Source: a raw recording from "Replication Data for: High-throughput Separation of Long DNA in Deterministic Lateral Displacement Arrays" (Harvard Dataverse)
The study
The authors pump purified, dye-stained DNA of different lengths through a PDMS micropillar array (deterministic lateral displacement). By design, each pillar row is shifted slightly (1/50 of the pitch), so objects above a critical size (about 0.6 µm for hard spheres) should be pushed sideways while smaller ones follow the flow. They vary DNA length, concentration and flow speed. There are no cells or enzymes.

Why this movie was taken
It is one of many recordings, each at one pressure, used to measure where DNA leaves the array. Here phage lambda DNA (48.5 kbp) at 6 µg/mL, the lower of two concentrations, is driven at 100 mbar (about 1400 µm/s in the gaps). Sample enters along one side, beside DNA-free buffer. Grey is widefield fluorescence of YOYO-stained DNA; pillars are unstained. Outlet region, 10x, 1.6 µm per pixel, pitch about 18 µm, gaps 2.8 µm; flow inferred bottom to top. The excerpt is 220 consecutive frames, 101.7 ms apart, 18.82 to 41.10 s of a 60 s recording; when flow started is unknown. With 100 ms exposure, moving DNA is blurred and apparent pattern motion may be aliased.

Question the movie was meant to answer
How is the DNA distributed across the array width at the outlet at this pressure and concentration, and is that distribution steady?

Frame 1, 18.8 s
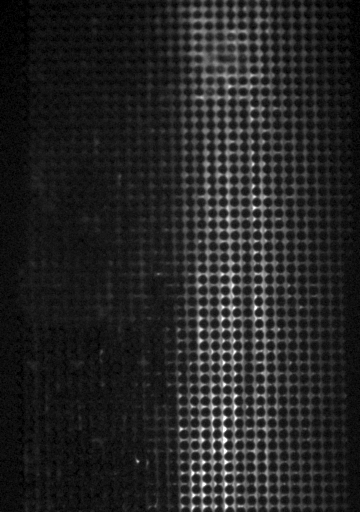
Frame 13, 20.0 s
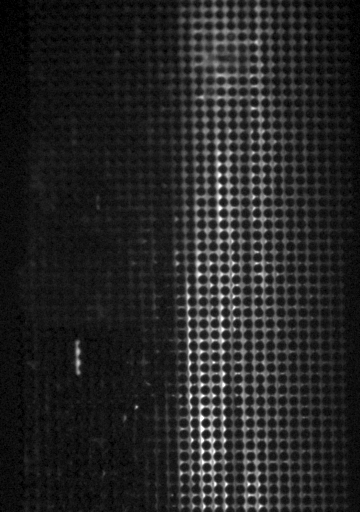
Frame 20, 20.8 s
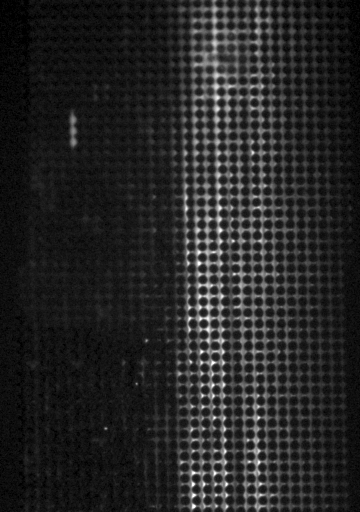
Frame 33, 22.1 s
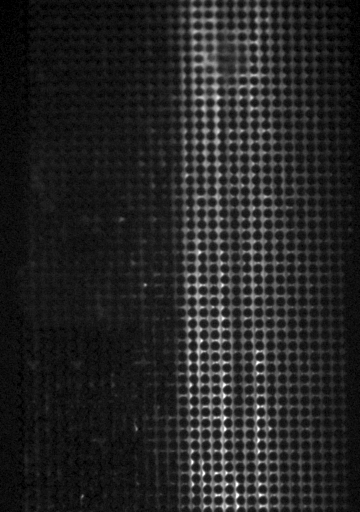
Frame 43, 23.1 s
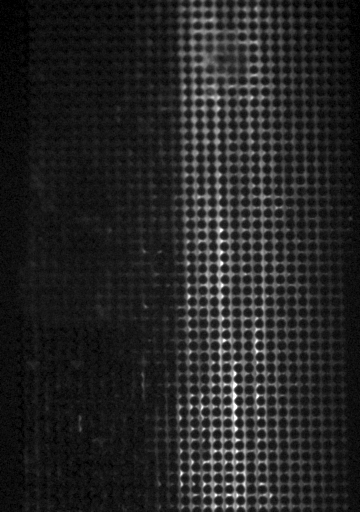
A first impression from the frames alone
Lane-confined DNA packets with sharp fronts at only 6 µg/mL, moving slower than the fluid. Frames: concentrated DNA enters and leaves single lanes as finite stretches with abrupt fronts and rears. Examples are the bright single lane near 23.1 s, the lane pair at 27.1-28.8 s and the leading lane at 34.1-36.3 s. Fronts move mostly at 150-300 µm/s (extremes about 50-350), while the carried aggregate moves at about 510 µm/s. Neighbouring lanes often differ in front speed at the same moment. Established: elastic DNA waves in pillar arrays are reported at about 400 µg/mL (PMC10893274), far above this sample. Inference: either DNA accumulates locally to an effective concentration high enough for collective behaviour, or slow near-pillar streamlines combined with a lane-by-lane uneven supply create packets without any wave. The first would be new at this concentration.

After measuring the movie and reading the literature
DNA packets drift along sorting lanes, cause unknown
In one movie of dilute DNA at an intermediate flow speed, DNA comes down single lanes between pillars in packets that hop one-way into the next lane and move at speeds also seen for lone bright objects in nearly empty lanes, so no collective wave is needed, although a weak effect of crowding on speed and the upstream cause remain untested.

The first reader asked whether dilute DNA moving in lane packets behaves collectively. The tests that would decide this (tracer chains inside a packet, a paired inlet view, a dilution series) cannot be run on these data, and two of my own measurements do not favour simple passive transport. In the six dense core lanes, crowded stretches move 4-18% faster in 6 of 6, though only one lane is significant alone; in three edge lanes they are significantly slower. Simulation shows that this test would not exclude weak coupling. And in the core the packets hold their contrast over the first 20 of 40 rows; only 4 of 11 lanes lose more than 20% there. I therefore lowered my confidence.

What is seen: packets in 10 of 10 lanes x=152-252, with slow variation of 17-36% at the entry row, while two diffuse lanes vary by 2-3%. They sit on the tilted pillar columns and are already formed at the first visible row. Brightness is steady and no frames repeat. Each image is projected through the channel depth, exposed for 100 ms and smoothed by 0.5 px. Depth projection mixes fast and slow layers, so it could make fine structure appear to outrun the envelope, but it cannot make packets tens of rows long. The 22 s excerpt limits how many packets are sampled.

What the speeds mean: the listed 1400 um/s is the gap mean; the pore mean is about 500 um/s. Packets at roughly 170-310 um/s travel at about half of it. Of 13 bright objects in nearly empty lanes, 10 move below 300 um/s (median 213), and the tracker finds none in reversed time. Slow motion therefore needs no crowding.

Packets are not truly confined. In 12 of 12 lanes the downstream signal matches the neighbour on one side better than the other (asymmetry 0.49, shuffled maximum 0.02). That is the side where undisplaced DNA exits at 2000 mbar, as ordinary zigzag motion predicts. The mechanism itself is inferred.

Comparable packets are absent from 4 of 4 other movies (CV 0.011-0.040 against 0.120), but these differ in pressure or concentration and blur hides structure at 2000 mbar. Uneven supply, loose aggregates or a speed-dependent upstream process could all make the packets.

The source paper averages this sample and reports instabilities only for concentrated T4 DNA. The nearest result, PMC10893274, ascribes low-speed stripes at about 65x more DNA to concentration fluctuations and inlet focusing. What remains new is one movie of lane-resolved packets with one-way handover in dilute DNA: modest, and of unknown cause.

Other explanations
1. Collective or elastic wave sustained in this field: about 0.12. For: no clear fading in the core; small positive density-speed trend in 6 of 6 core lanes; envelope slower than fine structure. Against: C/C* about 0.065; similar speeds of lone objects; negative density-speed trend in edge lanes; peaks only 1.3-2.3x the median.

2. Weak density-dependent drag or speed without a wave: about 0.2. Compatible with a check, not established.

3. Origin upstream by a flow-speed-dependent process (inlet instability, or the displacement/zigzag margin): about 0.35 as origin. For: contrast rises from 0.032 to 0.120 (10 to 100 mbar) and 0.011 to 0.040 (20 to 50 mbar). Against: one movie per condition, no inlet view.

4. Origin in uneven supply or loosely aggregated DNA: about 0.45 as origin. For: bright multi-pillar objects and CV above counting noise for independent chains (inference). Against: supply alone does not explain the low contrast at 10 mbar.

5. Aliasing, exposure or projection artefact: about 0.03 for the packets. They span tens of rows and move less than 3 rows per frame.

6. Whole-stream lateral wobble as sole cause: about 0.1. Neighbouring lanes nearly uncorrelated (mean r 0.08); total varies as for shifted lanes (p 0.11-0.88).

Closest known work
PMC10893274 (opened, passages read; nearest): lambda DNA at 400 ug/mL (C/C* about 4) in pillar arrays, waves at high speed. Its Figure 1 caption attributes vertical stripes at lower speed to sample concentration fluctuations plus viscoelastic focusing in inlet channels. Same: stripes of uneven DNA along the flow. Left as new: lane-resolved packets with one-way handover at about 65x lower concentration.

PMC9611613 (source, opened): same array; concentration variations along the stream, but in semidilute T4 at higher speed.

PMC10603618 (opened, passages read): lambda DNA at 400 ug/mL, triangular pillars, wave threshold De about 100-200. Different concentration and pillar shape.

PMC10907231 (abstract only): elastic turbulence can occur in dilute polymer solutions, so dilution alone does not rule elasticity out; straight channel, simulation.

Searches in checks returned nothing on packets in dilute DNA.

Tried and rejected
Withdrawn: equal speed of rising and falling edges as evidence. In simulation that ratio changes only from 1.08 to 0.97 across coupling -0.5 to +1.0, so it has no power. Withdrawn: 'packets weaken downstream' as a general claim, and 'pillar contrast is unchanged' (lane 197 loses 11%, lane 219 loses 23%). Corrected: linear-kernel gains are 0.55-1.32, not 0.8-1.3. Replaced: the 17 tracks of a check, which allowed lane hops and gave some impossible segment speeds, by 13 stricter tracks with a reversed-time control. Checked: the high-concentration movies really have lane tilt -0.0097 (pillar contrast 0.59-0.65 at that tilt, 0.06-0.08 at +0.02), so their low CV is not a sampling error. Flicker and duplicates: none. Neighbour inputs gave no consistent gain in the short-range kernel; handover shows over 28 rows. Fine-structure speeds near 520 um/s rest on low correlations (0.1-0.3). The 10 mbar movie gave no reliable packet lag.

